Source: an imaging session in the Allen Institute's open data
# Dendrites in visual cortex hear the mouse fidget

The mouse in this session sat almost still and watched moving stripes. About every five seconds it twitched, rocking the wheel beneath it by a degree or so. For a few inputs to its visual cortex, those twitches were the main event. Three spots on the imaged dendrites lit up with glutamate at most twitches, about as strongly as the best visual spot did for its favourite picture, and showed no measurable interest in the stripes. Two of them, 13 µm apart on one branch, kept such close time that they probably belong to one axon. The third also pulsed twice a second between twitches, in step with a faint rhythm of the body.

Visual inputs lay on the same branches. They were few, and about half had sharp, stable preferences for orientation. These dendrites therefore receive both a description of the screen and a prompt report of what the animal is doing, and the strongest carriers of the two messages are different inputs.

## The system and the experiment

A cortical neuron collects thousands of excitatory synapses on its dendrites. Each releases glutamate, with some probability, when its own axon fires. In the upper layers of visual cortex these axons come from neighbouring neurons, from deeper layers, from the thalamus and from other cortical areas. The neuron's spikes reveal only the outcome of this mixture. The fluorescent sensor iGluSnFR4f reveals the ingredients: it sits on the cell surface and flashes where glutamate arrives, and is sensitive enough to detect single vesicles in the living brain (Nature Methods, 2025; PMC12904790).

Here a fast two-photon microscope followed ten stretches of dendrite, about 420 µm in all, at depths of 110 and 168 µm in the visual cortex of a wild-type male mouse aged four and a half months. The dendrites probably belong to pyramidal neurons, but neither the cell type nor the number of parent cells is recorded. They carried 79 detectable glutamate sites, 64 in the upper plane and 15 in the lower. A site is a spot about a micrometre across, presumably one synapse or a few, although the terminal of a labelled axon passing by would look the same. Signals are given as a percentage of the site's resting brightness. A red voltage sensor was also under test, but it gave no usable signal in these data, so everything below concerns input.

The mouse had no task. After 30 seconds of grey screen it saw gratings drifting in 14 directions, seven times each, for two seconds at a time, with a few blank and stationary trials mixed in. This took six minutes, and imaging continued for three more with no record of screen or wheel.

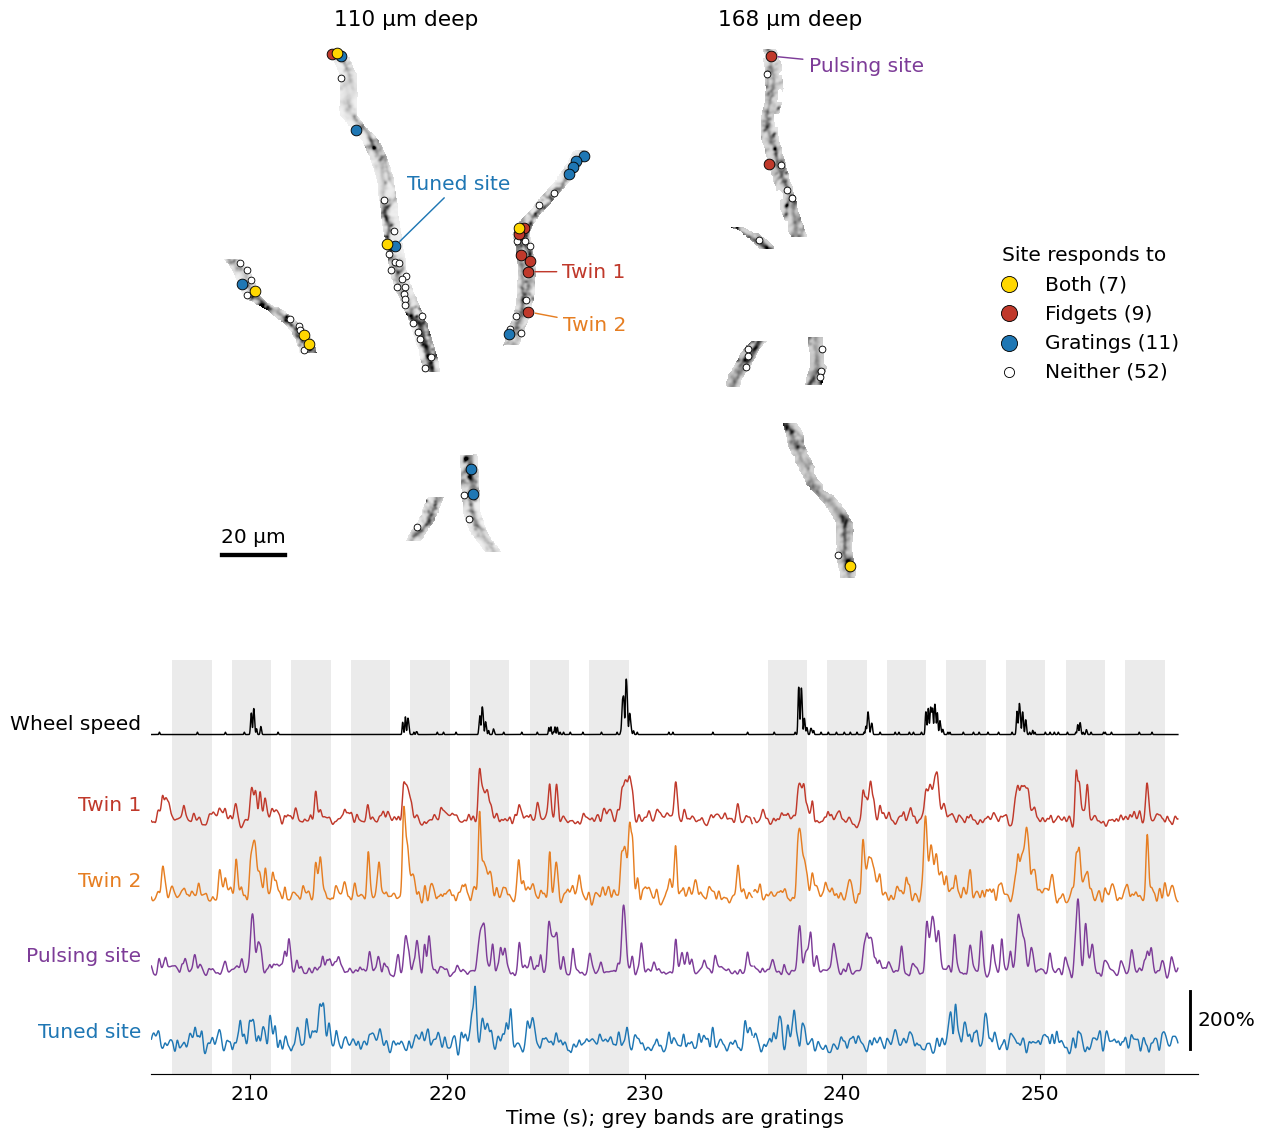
The map shows where the sites lay, and the traces show four of them beside the wheel. The mouse never ran for any length of time. It made three bouts of movement lasting three to five seconds, and 57 isolated twitches with a median duration of 0.6 seconds and a median wheel excursion of 0.9°. I call these fidgets, after the brief startle-like movements described in head-fixed mice by Ramadan and colleagues (2022; PMC9512619), although no video was available to confirm their form.

## One site in five reports a fidget

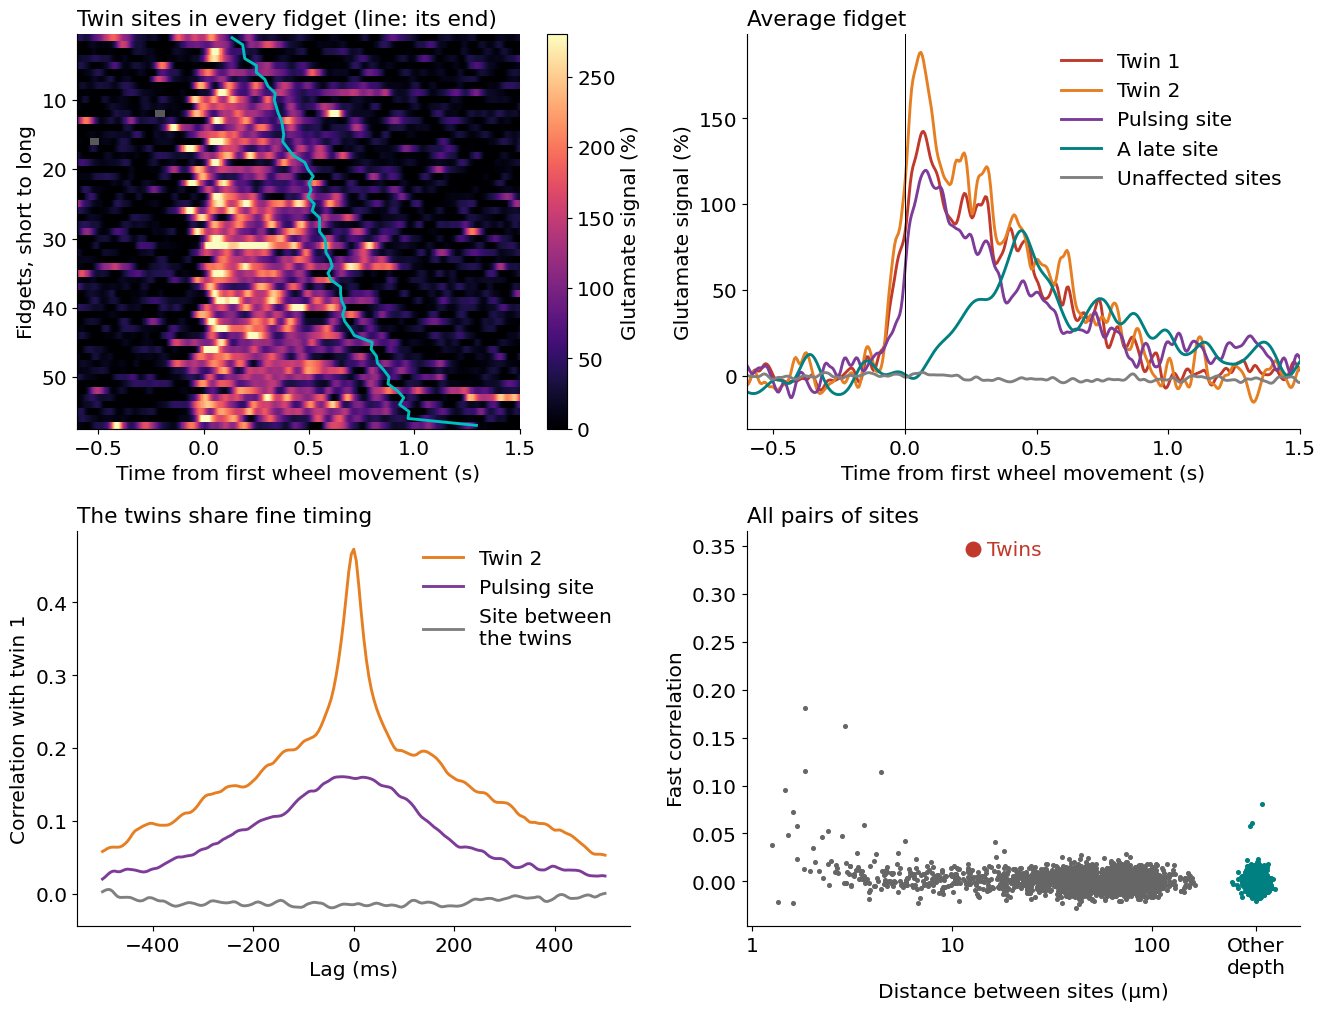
Glutamate rose during fidgets at 16 of the 79 sites, spread over five stretches of dendrite and both depths. Some were close neighbours that may share a signal, so they amount to about ten separate places. Three sites stood far above the rest. I call two of them the twins and the third the pulsing site. Their average responses peaked at 144%, 191% and 121%. Over the first 0.6 seconds they averaged 69 to 108%, against 6 to 40% for the other thirteen. For comparison, the strongest tuned site averaged 80 to 90% over the first 0.6 seconds of its response to its best grating. Gratings changed the three by only 2 to 3%, indistinguishable from nothing.

The twins hardly missed. In 55 of 57 fidgets, each exceeded a level that it reached in only 5% of still periods, although about one in five of their large bursts came with no detected movement. Their signal lasted about as long as the movement, so longer fidgets delivered more glutamate in total (rank correlation 0.69). The response was the same size whether or not a grating was showing, and gratings did not measurably provoke fidgets.

The news did not arrive everywhere at once. The twins began to rise about 65 ms before the wheel first moved and peaked 60 to 70 ms after. Seven of the thirteen weaker sites also rose within the first tenth of a second, but the other six reached half their peak only about 80 to 250 ms after the wheel moved. The early start does not prove that the twins carry a copy of a motor command. The brain itself began to shift about 120 ms before the wheel, so the body was already in motion, and touch or posture could have supplied the signal.

That shift raises the obvious worry that the flashes are just movement of the image. Several facts argue otherwise. The tissue moved about half a micrometre in a typical fidget, and the twins' response followed how far the wheel turned (rank correlation 0.61) but not how far the tissue shifted (0.01). The two long bouts imaged in full moved the tissue six times as far, yet the twins held at 120 to 150% throughout, only a little above their level in fidgets. All 16 increases survived a simple allowance for tissue position and 14 a stricter one, with the three large ones keeping about four fifths of their size or more. Ten other sites dimmed by about a tenth during fidgets, but only two passed the stricter check, so the evidence for reduced release is thin.

Other work shows that fidgets alter the activity of about 47% of excitatory neurons across visual areas and layers (Ramadan and colleagues). This session suggests how such a signal can reach a dendrite: through a few strongly driven inputs that start with the movement, and a larger number of weak ones, some of which follow later. My guess is that the early inputs come from outside visual cortex and the late ones from local neurons that they recruit. Thalamic axons in layer 1, just above these sites, are known to carry locomotion signals (Roth and colleagues, 2016, as summarised in PMC11888233), which makes the thalamus one candidate. Nothing here identifies the source, or separates movement from the brief arousal that may accompany it.

## Two of the movement sites probably share an axon

Most sites were independent of each other from moment to moment. For fluctuations faster than roughly a fifth of a second, the median correlation between sites more than 5 µm apart was 0.001, and 99% of those 2,996 pairs fell below 0.02. The twins, 12.7 µm apart, reached 0.35. Their agreement formed a sharp peak at zero lag, about 50 ms wide, on top of the broad hump that fidgets produce. It held throughout the recording, and it was still 0.25 while the wheel was at rest.

Responding to the same movements is not enough to cause this. The pulsing site shared the broad hump with the twins, but its fast correlation with them was only about 0.02. A spreading cloud of glutamate or of stray light does not fit either, because a site lying between the twins shared none of their activity.

The simplest explanation is one axon releasing at two places along the branch, so that each spike has a chance of appearing at both. Electron microscopy has shown single axons contacting the same dendrite two or more times, for example in the hippocampus (Bartol and colleagues, 2015; PMC4737657). Such doubling would make the message less vulnerable to release failures. Two tightly synchronised axons remain possible. If the one-axon reading is right, the three strongest movement sites represent just two presynaptic neurons.

One other group hinted at a shared source. Three sites within 4.4 µm of each other kept time with a single site in the deeper plane. Their fast correlations with it, 0.06 to 0.08, were the three highest of 960 pairs spanning the two depths. During one large fidget, left out of that estimate, all four flared to between 380 and 790%. They could be fed by one branching axon, or they could be terminals of a labelled axon passing through both planes.

## One site pulses with a rhythm of the body

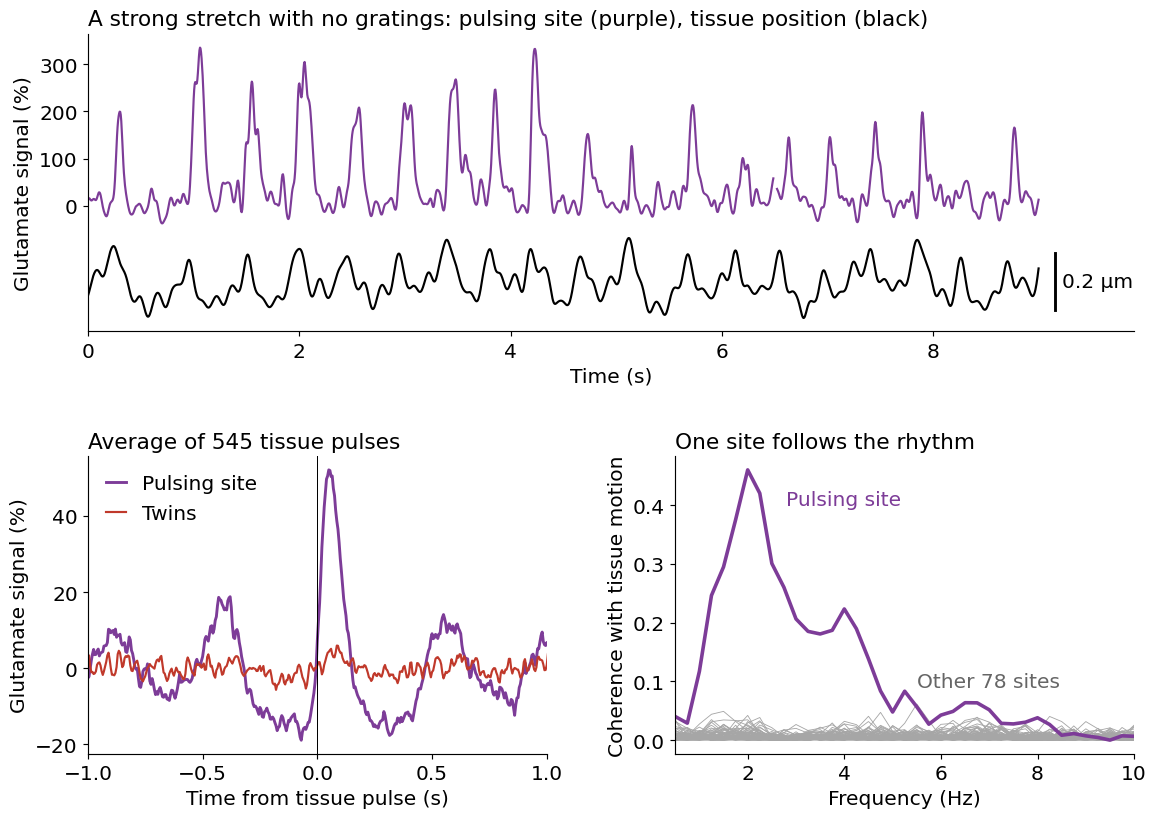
Between fidgets the pulsing site did something no other site did. It flashed in trains at 1.8 to 2.2 Hz, with single flashes reaching 200 to 300% in strong stretches. The gratings also cycled at 2 Hz, but they were not the cause. The rhythm was present on the opening grey screen and after the gratings had ended, and it was not locked to their onset.

It was locked instead to a tiny rhythmic displacement of the brain, about 0.17 µm, measured independently in the other imaging plane. The resting wheel trembled faintly in the same rhythm. On average, glutamate peaked 50 ms after the displacement and swung by about 70% of resting brightness over the cycle. Coherence, which runs from zero for unrelated rhythms to one for perfectly coupled ones, averaged 0.39 in a band around 2 Hz, both during and after the gratings. None of the other 78 sites reached 0.05 in that band.

A signal that follows tissue motion deserves suspicion, and this site did show a weak coupling (0.05) to a second vibration near 7 Hz, possibly the heartbeat. Some contamination is therefore plausible. But slow displacements three times larger than the pulses changed its brightness by less than 20%. The flashes also lagged the motion, and some clear pulses passed with no flash at all. That pattern fits an axon that fires, or releases, on some cycles and skips others better than a bright spot sliding in and out of view.

My guess is that the rhythm is breathing, or a facial movement tied to it. Electrical rhythms coupled to respiration have been recorded over mouse visual cortex, although in many regions it is uncertain whether they arise locally (Tort and colleagues, 2018; PMC5915406). This site may be one local input of that kind. Breathing was not measured, and it is a single site in a single mouse.

## Visual input is sparse, and about half of it is sharply tuned

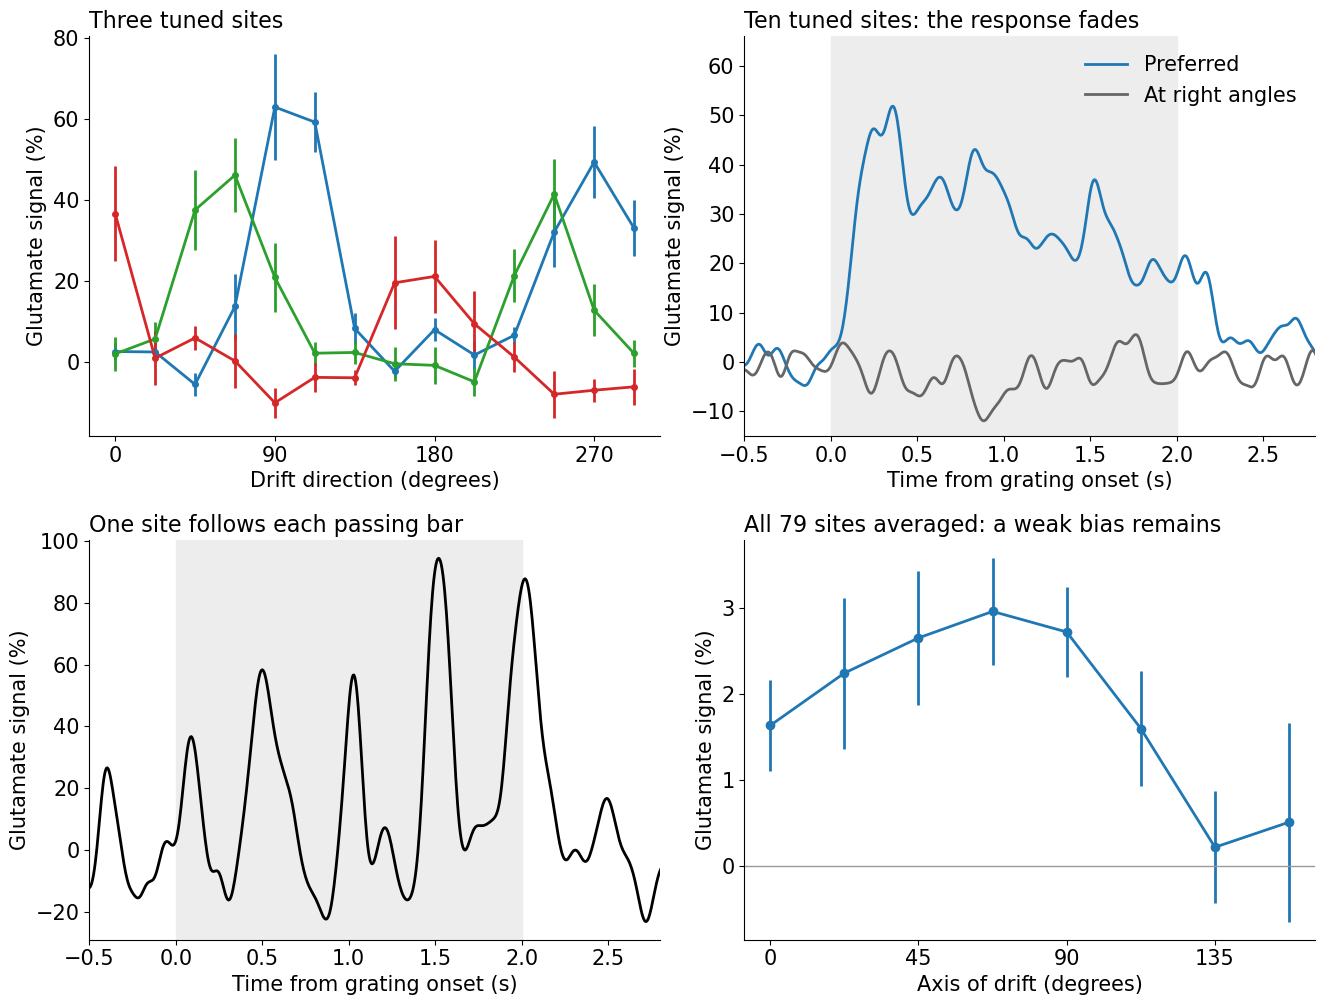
Gratings affected 18 of the 79 sites. Thirteen rose on average, two fell, and three more responded only selectively. Ten of the 18 were tuned, meaning that their response depended on the direction of drift. On trials not used to choose its preference, a tuned site rose by an average of 31% for its best grating and changed by −3% for one at right angles. The median half-width of tuning was 22°, about as narrow as this set of directions can resolve. The pooled response reached half its peak about 125 ms after the grating appeared. With all periods of movement left out, 14 of the 18 sites, and at least seven of the ten tuned ones, still passed. Blank trials evoked nothing detectable.

Five tuned sites also followed the individual bars. The clearest flashed once per cycle, with a 2 Hz modulation (37%) about twice its mean response. This is the behaviour of a simple cell or a thalamic relay cell, whose receptive field has fixed light and dark regions. The narrow tuning of the ten suggests that most of their axons come from cortical neurons, though some thalamic cells are tuned too.

Tuned neighbours tended to agree. The six pairs less than 5 µm apart differed in preferred orientation by 15° on average, against 45° for more distant pairs (p = 0.006). Earlier work finds little such order over micrometre distances (discussed in PMC12904790), and I would not overturn it on this evidence. The six pairs come from only four clusters, and several shared some fast fluctuations, as they would if light or glutamate spilled between them. All ten tuned sites lay in the upper plane, but the lower plane had too few sites to establish a difference with depth.

The preferences did not cancel out. Six of the ten tuned sites favoured drift along axes between 55° and 76°, and the plain average of all 79 sites rose by 3% for that orientation against 0.5% at right angles (p = 0.02). A neuron could inherit a weak preference just by adding such inputs, and sharpen it through its stronger synapses or its spike threshold, although these sites may belong to several cells.

## The two messages overlap at weaker sites

The strongest movement sites ignored gratings, but the separation was not general. Seven sites responded to both gratings and fidgets, and four of these were tuned. Any response is easier to detect at a bright site, and with that allowed for, chance would give about four mixed sites, so the excess is uncertain (p = 0.07). Movement did not consistently alter the tuned sites' responses to their better gratings: the average change was a few percentage points at most, though it rests on few trials.

Mixed sites are what one would expect from local visual neurons that themselves receive movement input and pass both signals on. Two different synapses within one spot would look the same, as would spillover, and five of the seven had a responsive neighbour within 3.5 µm. The remaining 52 sites showed neither a grating response nor a fidget increase. They were only about 60% as bright as the responsive ones, and only one grating size and speed was tried, so they should not be called silent.

## Visual input fades over seconds and holds over minutes

During a preferred grating, the tuned sites lost about two fifths of their signal, falling from 39% in the first half second of the response to 23% in the last half second of the stimulus (p = 0.01). Sites differed widely. One dropped from 70% to 23%, while three barely changed. Adaptation of the presynaptic neurons' firing and depletion of their vesicles are both likely causes, and glutamate alone cannot separate them. Either way, the drive has already weakened before the dendrite does anything with it.

No fading was detectable across trials. The preferred response averaged 28% in the first three repeats and 29% in the last three, about three minutes later. Preferred orientation moved by a median of 7° and never by more than 15°. The five sites that could be identified as tuned from early trials alone moved just as little, so this stability is not merely a product of selection.

The movement input did not habituate either. The twins' response in the first 0.4 seconds of a fidget grew from 99% in the earlier half of the fidgets to 127% in the later half. The later fidgets were larger (a median of 1.1° against 0.9°) and resting fluorescence dimmed by about 9% over the same period, so the growth need not mean that the synapses changed. Large twin bursts occurred about 13 times a minute during the protocol and 14 times a minute afterwards. The recording is too short to say what happens over an hour.

## One site reveals a fidget, and about five give a rough orientation

On held-out stretches of the recording, 0.4 seconds of signal from the best single site distinguished fidgets from stillness with 95% accuracy, where chance is 50%. It caught 52 of 57 fidgets with 1% false alarms. Three sites gave 98%. Without the twins and the pulsing site, the rest together still gave 93%, or 86% after allowance for tissue motion, so the weaker sites carry a usable copy of the message.

Orientation is a harder question, with eight possible answers and a chance level of 12.5%. Given two seconds of signal, the best site was right 29% of the time, the best five 50% and the best ten 52%. With ten, 87% of answers were within one 22.5° step of the truth. Ten random sites managed only 21%, and all 69 untuned sites together did no better. The measurable information about orientation was concentrated in a handful of inputs.

The size of a glutamate flash does not give the strength of the current it causes, and these data cannot show whether a fidget makes the receiving cell fire. They do show that a mouse which a running-speed threshold would probably class as resting was sending a few sites in its visual cortex a large, well-timed glutamate signal every few seconds.

